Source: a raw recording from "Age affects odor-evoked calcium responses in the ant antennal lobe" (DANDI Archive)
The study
The authors image calcium in the antennal lobe of living clonal raider ants (Ooceraea biroi, clonal line B) and ask whether odour coding differs between ants about two weeks old (nurse-like) and about two months old (forager-like). Ants received five general odorants, two alarm pheromones or paraffin oil solvent; odours were at 3% or 48%.

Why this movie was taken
It is one of many recordings across odours, concentrations, ages and individuals, not chosen for its content. A 15-day-old worker received 3% propionic acid, a general odorant, triggered from 2.4 to 7.4 s. GCaMP6s in Orco-positive olfactory sensory neurons reports calcium in their axons in the glomeruli. Two-photon, right antennal lobe; up is lateral, right is anterior (the picture may be rotated or mirrored). Top row: mean of 4 planes 25-70 µm deep; bottom: 4 planes 85-130 µm deep; glomeruli outside these are missed. Left: fluorescence, contrast set separately per row. Right: dF/F against the first 3 volumes (dark grey none, brighter a rise, black a fall). 40 volumes, 1.21 s apart, 0 to 47.18 s; 0.385 µm per pixel. Planes were aligned in x and y only; depth motion and bleaching are uncorrected and can produce flicker, mottling or slow dimming.

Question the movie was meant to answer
Does calcium in the glomeruli change around the odour pulse, and if so where, when and in which direction?

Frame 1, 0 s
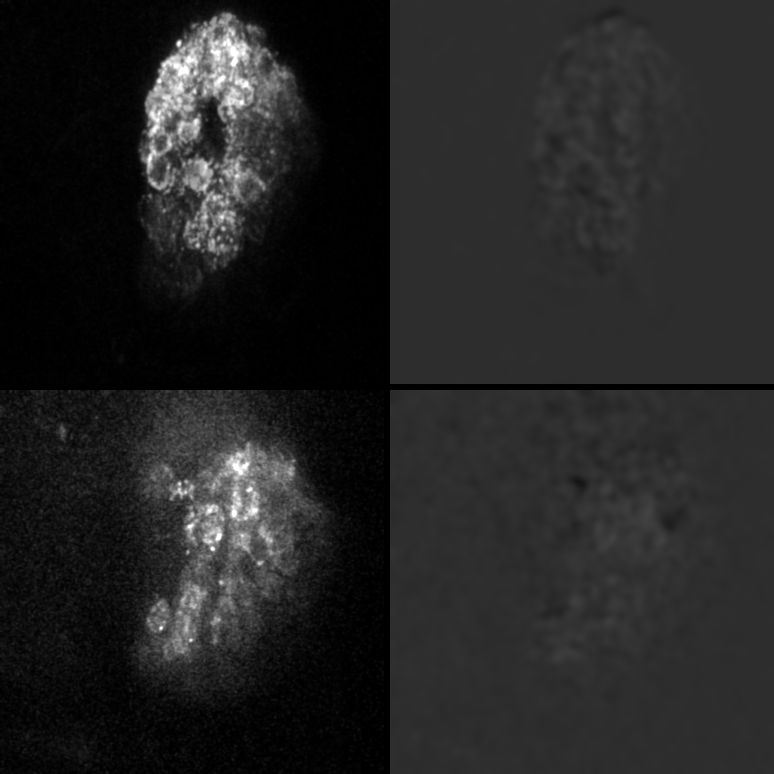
The axons of Orco-positive olfactory sensory neurons fill this antennal lobe, the ant's first olfactory relay. Their cell bodies lie in the antenna, where odorant receptors paired with the co-receptor Orco form odour-gated cation channels. Neurons with the same receptor generally converge on one glomerulus, so an odour becomes a spatial pattern of active glomeruli, read by projection neurons and shaped by local interneurons. Clonal raider ants have roughly 500 glomeruli. When spikes reach the terminals, calcium enters and drives transmitter release, and GCaMP6s reports that calcium with a decay of a second or more.

Resting GCaMP6s fluorescence already outlines the glomeruli: several have bright, punctate rims around dimmer centres, in both slabs, as expected if sensory terminals crowd the glomerular shell, as in other Hymenoptera. The puncta are probably axonal varicosities. The dark gap in the shallower slab is probably neuropil or tract without labelled axons.

The axons are at rest, 2.4 s before the propionic acid trigger. dF/F shows only faint mottling, but this volume helps define the baseline, so flatness is partly built in. In flies, many acids act through ionotropic receptors without Orco; if ants are similar, some of the acid response could be invisible here.

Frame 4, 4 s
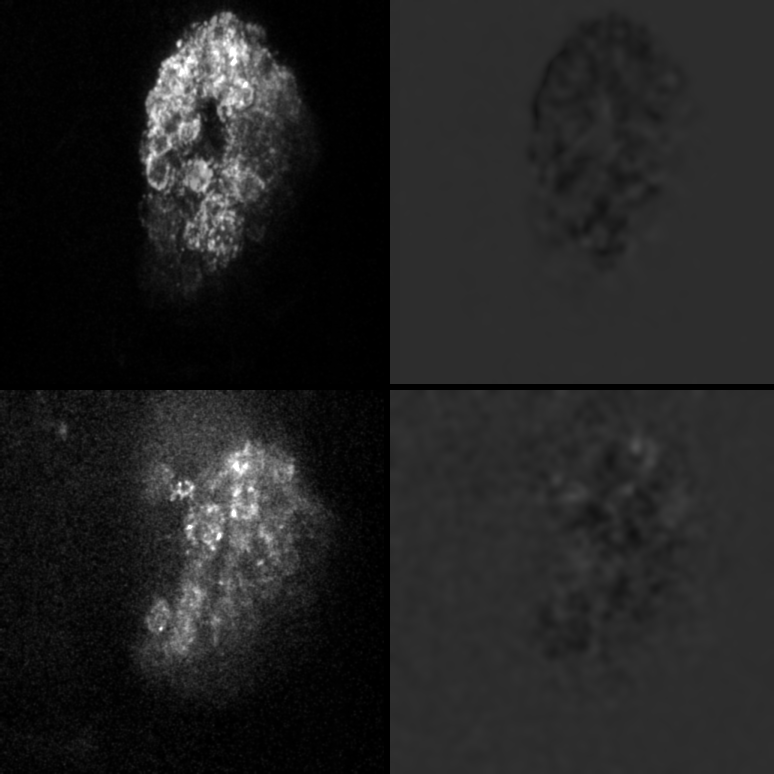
The sensory axons show no clear calcium response about 1.2 s after the propionic acid trigger. No glomerulus in either slab brightens as a whole, as it would if many axons of one receptor type fired together. Odour still has to reach the antenna and GCaMP6s takes a few hundred milliseconds to rise, so a weak or late response remains possible.

The axons instead show a faint, patchy dip in dF/F across both slabs. Lower resting firing, or GABA from local interneurons reducing calcium entry at the terminals, could lower the signal. However, the axons were already dimming before the odour: both slabs lost 2 to 3% by 1.2 s and about 6% by the volume at 2.4 s, when the trigger had only just begun. The dip also ignores glomerular borders, so bleaching and slight tissue movement in depth are more likely causes. A faint rise of about 10% near the lateral end of the deeper slab is the clearest candidate for local activation, and it must persist to count.

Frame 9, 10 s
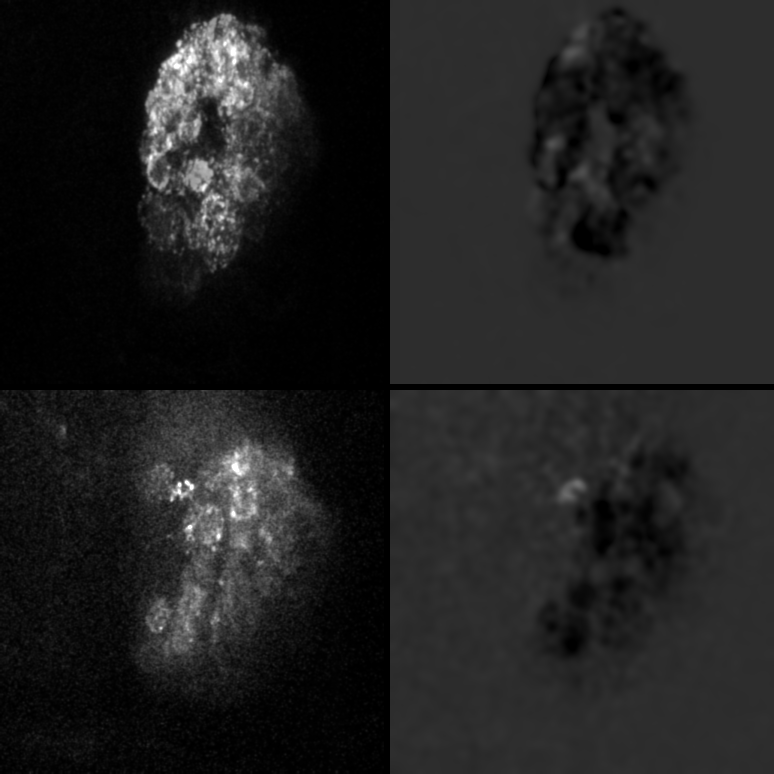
The sensory axons lose GCaMP6s signal across most of both slabs, by about 12% at 10 s, but terminals at the posterolateral edge of the shallower slab do the opposite. They brighten from about 6 to 7 s, late in the odour pulse, to roughly 10 to 20% above baseline, and hold that level at 10 s. Calcium entering as one or a few neighbouring glomeruli answer propionic acid could do this. In a second propionic acid trial from this ant the same patch brightens at about the same time; in its trial with an alarm ketone it does not. Yet the fine pattern of puncta also shifts at 7 s, so odour-timed tissue movement could reproduce the patch too.

The wider loss continues after the trigger ends at 7.4 s. Odour-driven suppression is possible, but in the shallower slab some rims fade while a ring appears within the medial cluster, so drift in depth, with bleaching, is more likely.

In the deeper slab, one small, isolated glomerulus at the posterior edge brightens from about 6 s to about 20% above baseline at 10 s. A late peak does not exclude an odour response: a glomerulus responding to the alarm ketone in this ant also peaks near 10 to 12 s. However, this small glomerulus does not brighten in the second propionic acid trial, so drift is more likely. The earlier lateral candidate has faded and no longer counts.

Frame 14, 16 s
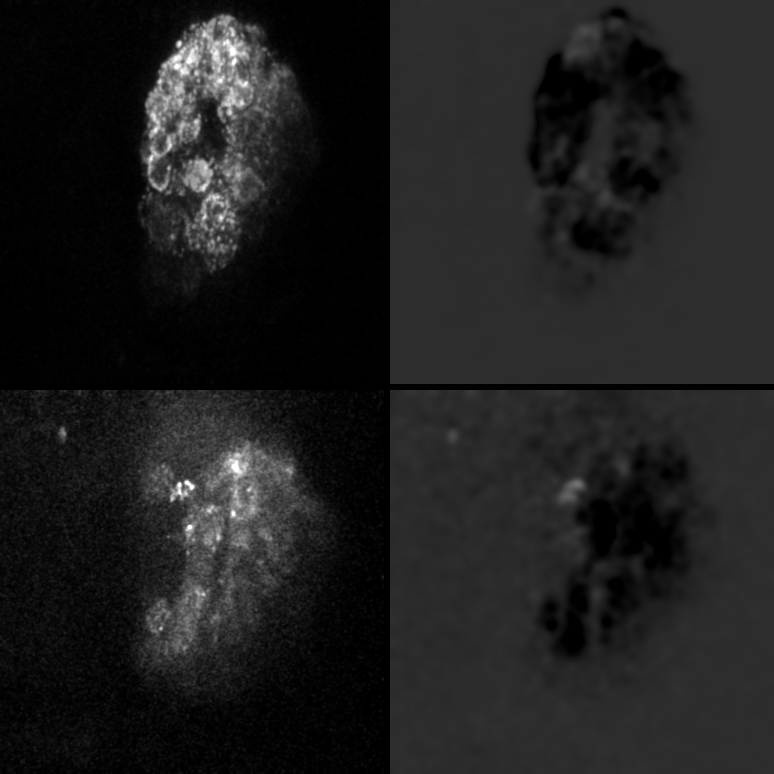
The sensory axons do not return to their resting signal: about 8 s after the propionic acid trigger ended, the loss of GCaMP6s fluorescence has reached about 16% in the shallower slab and 19% in the deeper one. Inhibition tied to the odour should usually ease once the stimulus clears, although lingering odour or prolonged GABA release could extend it. Here the deeper glomeruli briefly regain a little signal at about 12 s, then lose it again, while some of their rims fade, a dark cleft between them sharpens, and posterior rims in the shallower slab become clearer. Changing tissue depth, probably with bleaching, explains this better than synchronous inhibition.

The terminals at the posterolateral edge of the shallower slab remain the exception. They slip toward baseline at 12 s, then stay slightly above it to 16 s while the surrounding axons dim, which a slowly clearing odour response or a shifted section could both produce.

The small posterior glomerulus in the deeper slab also stays bright but stops rising, dipping slightly at 12 s. Its plateau alone decides little, because glomeruli can stay active for seconds after an odour ends, as in carpenter ants (PMC2841603); the changing anatomy around it still favours drift.

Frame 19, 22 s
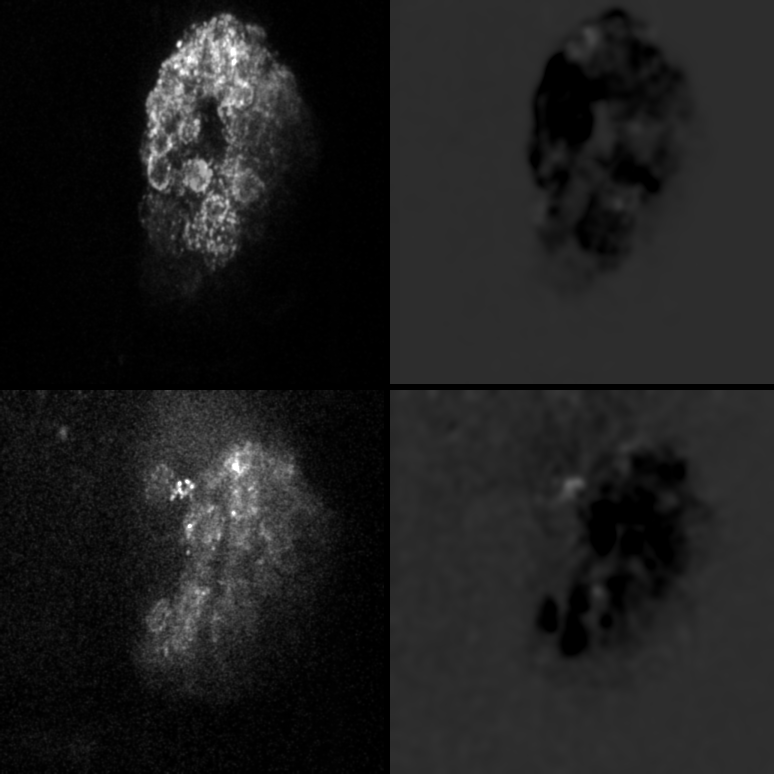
The sensory axons still show no general recovery about 14 s after the propionic acid trigger ended, and the one raised patch in the shallower slab fades. Terminals at its posterolateral edge stay slightly above baseline until 18 s, then drop to or below it by 19 s. Calcium clearing after a response would usually decline more gradually, so this step suggests movement at least in part. The dip in GCaMP6s signal persists in both slabs but is redistributed, strengthening inside the posterior glomeruli of the shallower slab. As it shifts, ring-shaped terminal shells become clearer beside the unlabelled gap and in the medial cluster, while the cleft between the deeper glomeruli blurs again. Different parts of each glomerulus are probably moving through the imaged planes, over some bleaching; lasting inhibition cannot be excluded but would not explain the changing outlines.

The small posterior glomerulus in the deeper slab also dims sharply at about 19 s, then recovers within one volume. A speck well outside the lobe fades at 19 s and returns. Such a shared lapse suggests brief tissue movement rather than a pause in firing, so this glomerulus is now a weak candidate for an odour response.

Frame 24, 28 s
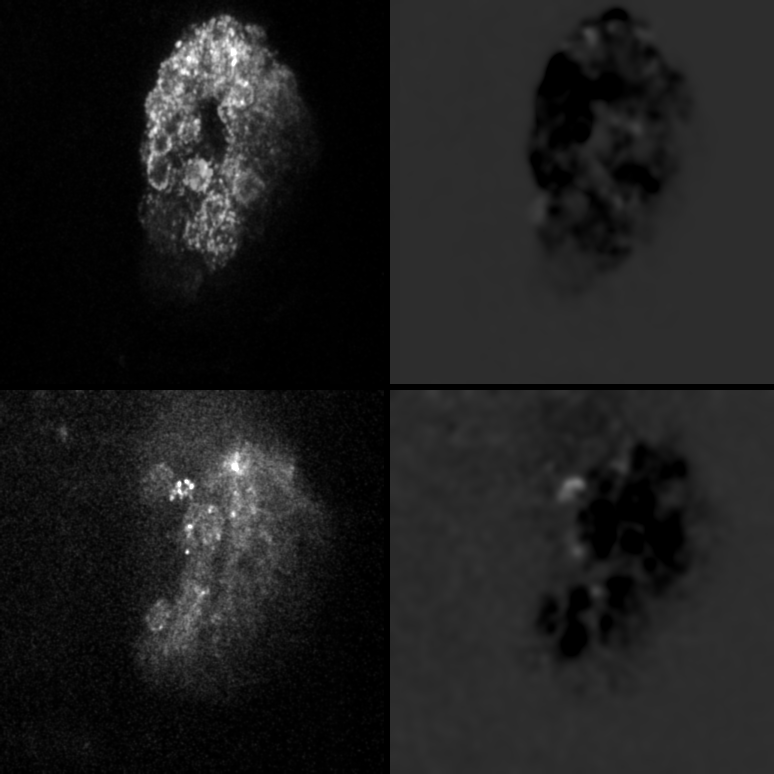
The sensory axons remain below their baseline signal about 20 s after the propionic acid trigger ended, with no spread of activation through either slab. Most of the GCaMP6s loss in the deeper slab is now stable, while the dip inside the medial glomeruli of the shallower slab becomes patchier. A lasting offset like this fits a shifted imaging depth plus bleaching better than inhibition that should have been easing.

At the posterior edge of the deeper slab, the terminals of the small glomerulus brighten again at 27 to 28 s, as a crescent rather than a whole glomerulus. Just medial to it, a second cluster of puncta brightens at 27 s and partly fades by 28 s. Late spontaneous firing is possible, but terminals along one edge probably moved into focus together. The speck outside the lobe also flickers, brightening at 24 s and dimming at 25 s, so movement continues.

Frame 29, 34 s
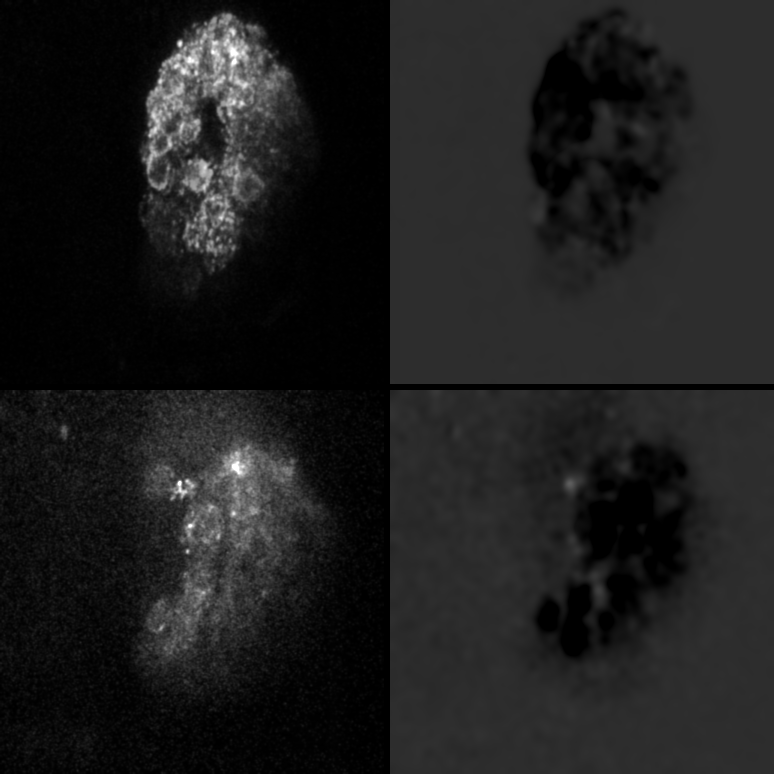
The sensory axons still show no activation, and a one-volume tissue jerk at about 30 s is this interval's main event. The GCaMP6s loss in the shallower slab breaks into sharp patches at 30 s, the shell of the anterior-medial glomerulus blurs, and both signal and anatomy largely return by 31 to 33 s. Terminals throughout a slab would not fall silent and recover together while their outlines change. Around this jerk the loss stays near 20% in the shallower slab and 25% in the deeper one. About 27 s after a 5 s pulse of propionic acid ended, inhibition should probably have eased, so the persistent loss again favours shifted depth plus bleaching.

The small posterior glomerulus in the deeper slab loses most of its crescent by 29 s, leaving a small bright spot that wavers and is faint by 34 s. GCaMP6s decay could contribute, but the puncta also merge into a star-like cluster, as if different axonal varicosities had entered the plane. At the posterior-medial end of that slab, another glomerulus blurs from a clear ring to a fragment as its dip deepens. Its terminal shell has probably moved partly out of focus, rather than its axons falling silent.

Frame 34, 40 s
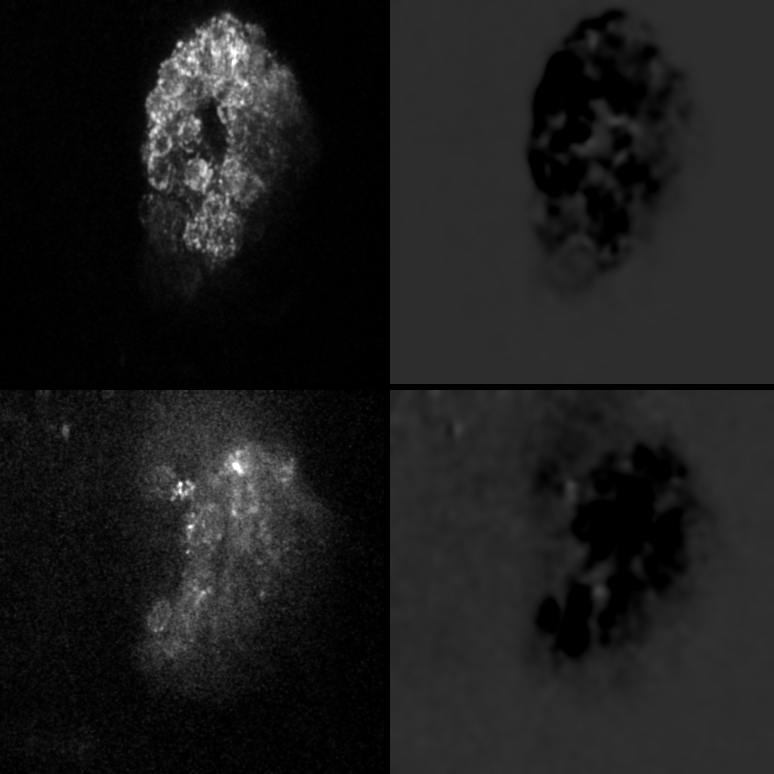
The sensory axons still show no activation that could be tied to propionic acid, and an abrupt loss of GCaMP6s signal at about 40 s is best explained by tissue movement. Apart from a brief deepening at 35 s, mostly in the deeper slab, the dip stays fairly steady until 39 s. Then within one volume it deepens by about 4% of baseline in both slabs and breaks into sharper patches across the shallower one, much as at 30 s. At the same moment, the terminal shell of an anterior-medial glomerulus there blurs and the posterior rims change shape. The speck outside the lobe also shifts slightly, so the jerk is not confined to labelled axons.

The posterior-medial glomerulus in the deeper slab shows a nearly complete ring again by 39 s, while its average signal is still about a third below baseline, then dims further during the jerk. Its outline and its brightness are changing separately, as expected if its shell is moving through focus rather than its axons changing their firing.

The small posterior glomerulus regains its crescent at 36 to 38 s, then fades by 39 to 40 s. Spontaneous firing could do this, but its repeated waxing and waning, about 30 s after the trigger ended, does not look odour-locked.

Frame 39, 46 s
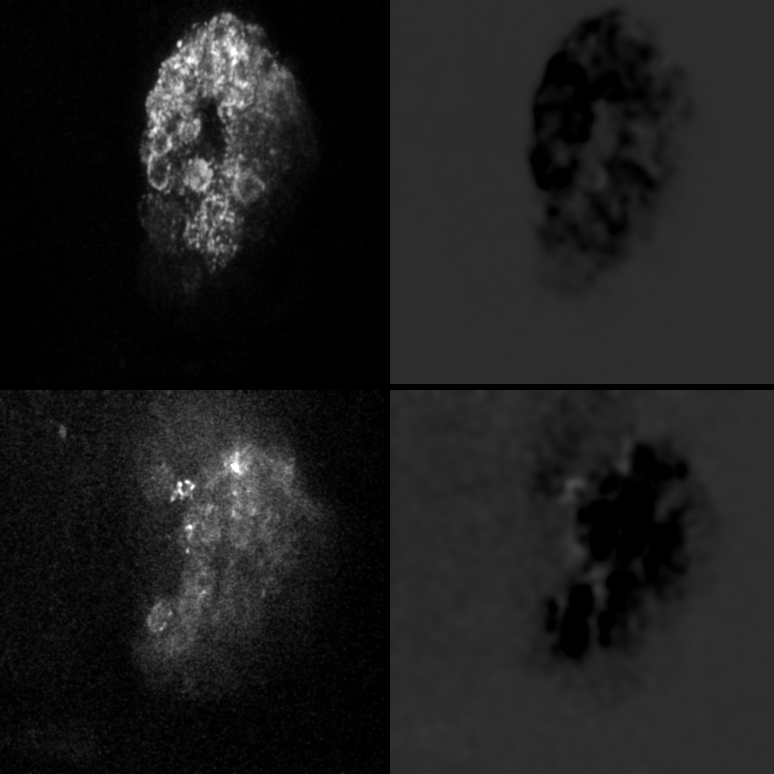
The sensory axons regain much of the GCaMP6s signal they lost at 40 s, mostly within two volumes, but they do not return to baseline. In the shallower slab the sharp patches of loss soften by 42 s, and the shell of the anterior-medial glomerulus closes back into a clear ring. Signal and anatomy returning together support a brief tissue jerk that largely reversed, rather than a pause in firing. The loss along that slab's posterior margin and across most of the deeper slab remains, as a lasting depth offset plus bleaching would produce.

In the deeper slab, the posterior-medial glomerulus recovers most: its signal climbs from about 40% below baseline at 40 s to about 20% below by 44 to 46 s, as its punctate ring sharpens. Renewed firing cannot be excluded, but a shell returning to the plane would brighten and sharpen together. The small posterior glomerulus regains its crescent at 41 to 42 s and then weakens again by 46 s, more like shifting focus than late firing.

Near the end of the recording, these slabs show no odour-locked response to 3% propionic acid that can be separated from movement. Weak responses, activity in glomeruli outside the slabs, or Orco-independent detection remain possible.

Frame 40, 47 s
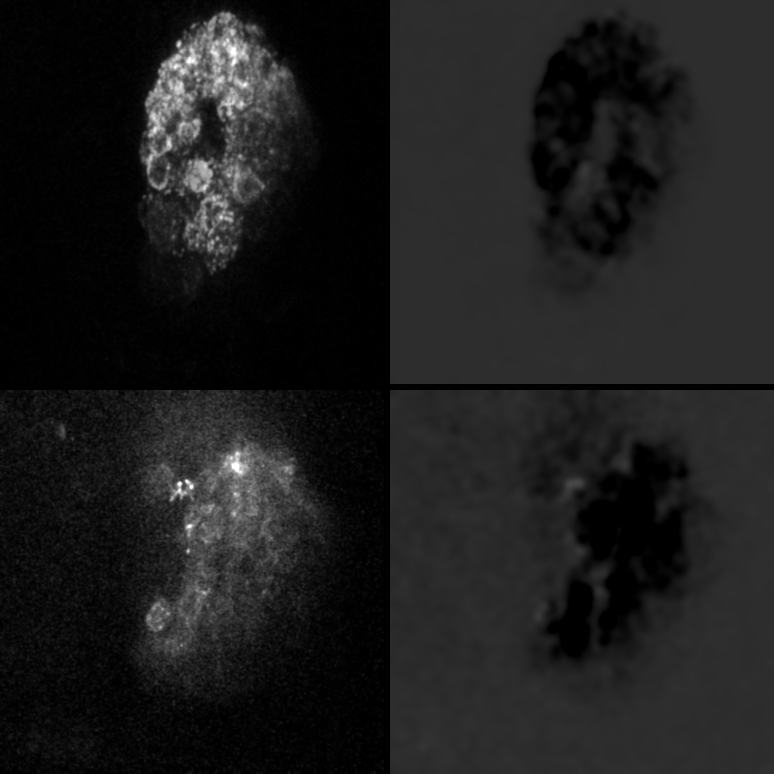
The sensory axons end the recording about 20% below baseline in the shallower slab and 30% in the deeper one, without a clear late response to propionic acid. The loss in the shallower slab barely changes in the last volume and the shell of the anterior-medial glomerulus keeps its outline, so the tissue does not jerk here as it did at 30 and 40 s.

In the deeper slab, the posterior-medial glomerulus brightens further, from about 20% to 10% below baseline, as its bright puncta complete a ring, and the dip at its posterior edge gives way to a faint rise. Late firing is possible, but 40 s after the trigger ended and with the ring sharpening at the same time, a shell moving into focus is more likely. The small posterior glomerulus stays near baseline as a star-like cluster.

No rise or fall in these slabs can be assigned to the odour with confidence. One trial with this much movement cannot show that the axons were silent, because a weak response or mild inhibition could be hidden.

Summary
Orco-positive sensory neurons carry odour signals from the antenna to glomeruli, where spikes admit calcium, GCaMP6s brightens and the terminals release transmitter. At 0 s their resting terminals outline many glomeruli as punctate shells. Propionic acid was triggered from 2.4 to 7.4 s. The axons were already dimming before the trigger, were about 12% below baseline at 10 s, and ended about 20% (shallower slab) and 30% (deeper slab) below it. Glomerular outlines changed with the signal, and two one-volume jerks, at 30 and 40 s, largely reversed. Drift in depth, probably with bleaching, explains this better than sustained inhibition. Against the general loss, terminals at the posterolateral edge of the shallower slab rose by roughly 10 to 20% from about 7 s, stayed slightly raised to 18 s, then fell below baseline. A small glomerulus at the posterior edge of the deeper slab brightened from about 6 s, peaked near 10 s, then waxed and waned until the end.

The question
The movie answers only partly. Fluorescence falls in both slabs around the pulse, but this cannot be read as a calcium fall: it starts before the odour, persists to 47 s and accompanies changing anatomy. A second propionic acid trial from this ant has a much smaller loss in the deeper slab, and lobes given alarm pheromones dim too. The best candidate for a rise is the posterolateral patch. In the second propionic acid trial the same patch rises at about the same time, and in this ant's trial with an alarm ketone it does not. However, fine anatomy shifts as it appears, so movement that follows the odour could mimic it. The small posterior glomerulus did not rise in the second trial and is a weaker candidate. Thus I see a possible weak activation but no secure one at 3% propionic acid. Mild inhibition, glomeruli outside the slabs and Orco-independent detection remain possible. More repeats, solvent trials and depth correction would be needed.

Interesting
1. The small posterior glomerulus has a few coarse, bright puncta, unlike the finer texture elsewhere. Its axons may form large varicosities or be few in number. I am confident of the texture, but not of the cause or whether it is a whole glomerulus. High-resolution stacks and presynaptic staining across several ants would test this.

2. Some glomeruli appear as shells, whereas others, including the medial cluster in the shallower slab, look filled with puncta (0 and 47 s). Receptor axons may innervate glomeruli in different patterns, but a section through a shell's cap also looks filled, so confidence is low. Fine depth stacks with a neuropil stain would separate these.

3. The dark gap in the shallower slab persists throughout, so it is probably a stable structure rather than silent axons. It could be a tract, interneuron neuropil or Orco-negative glomeruli; which one is a guess. Synapsin and Orco staining, with tracing of projection neurons, would identify it.

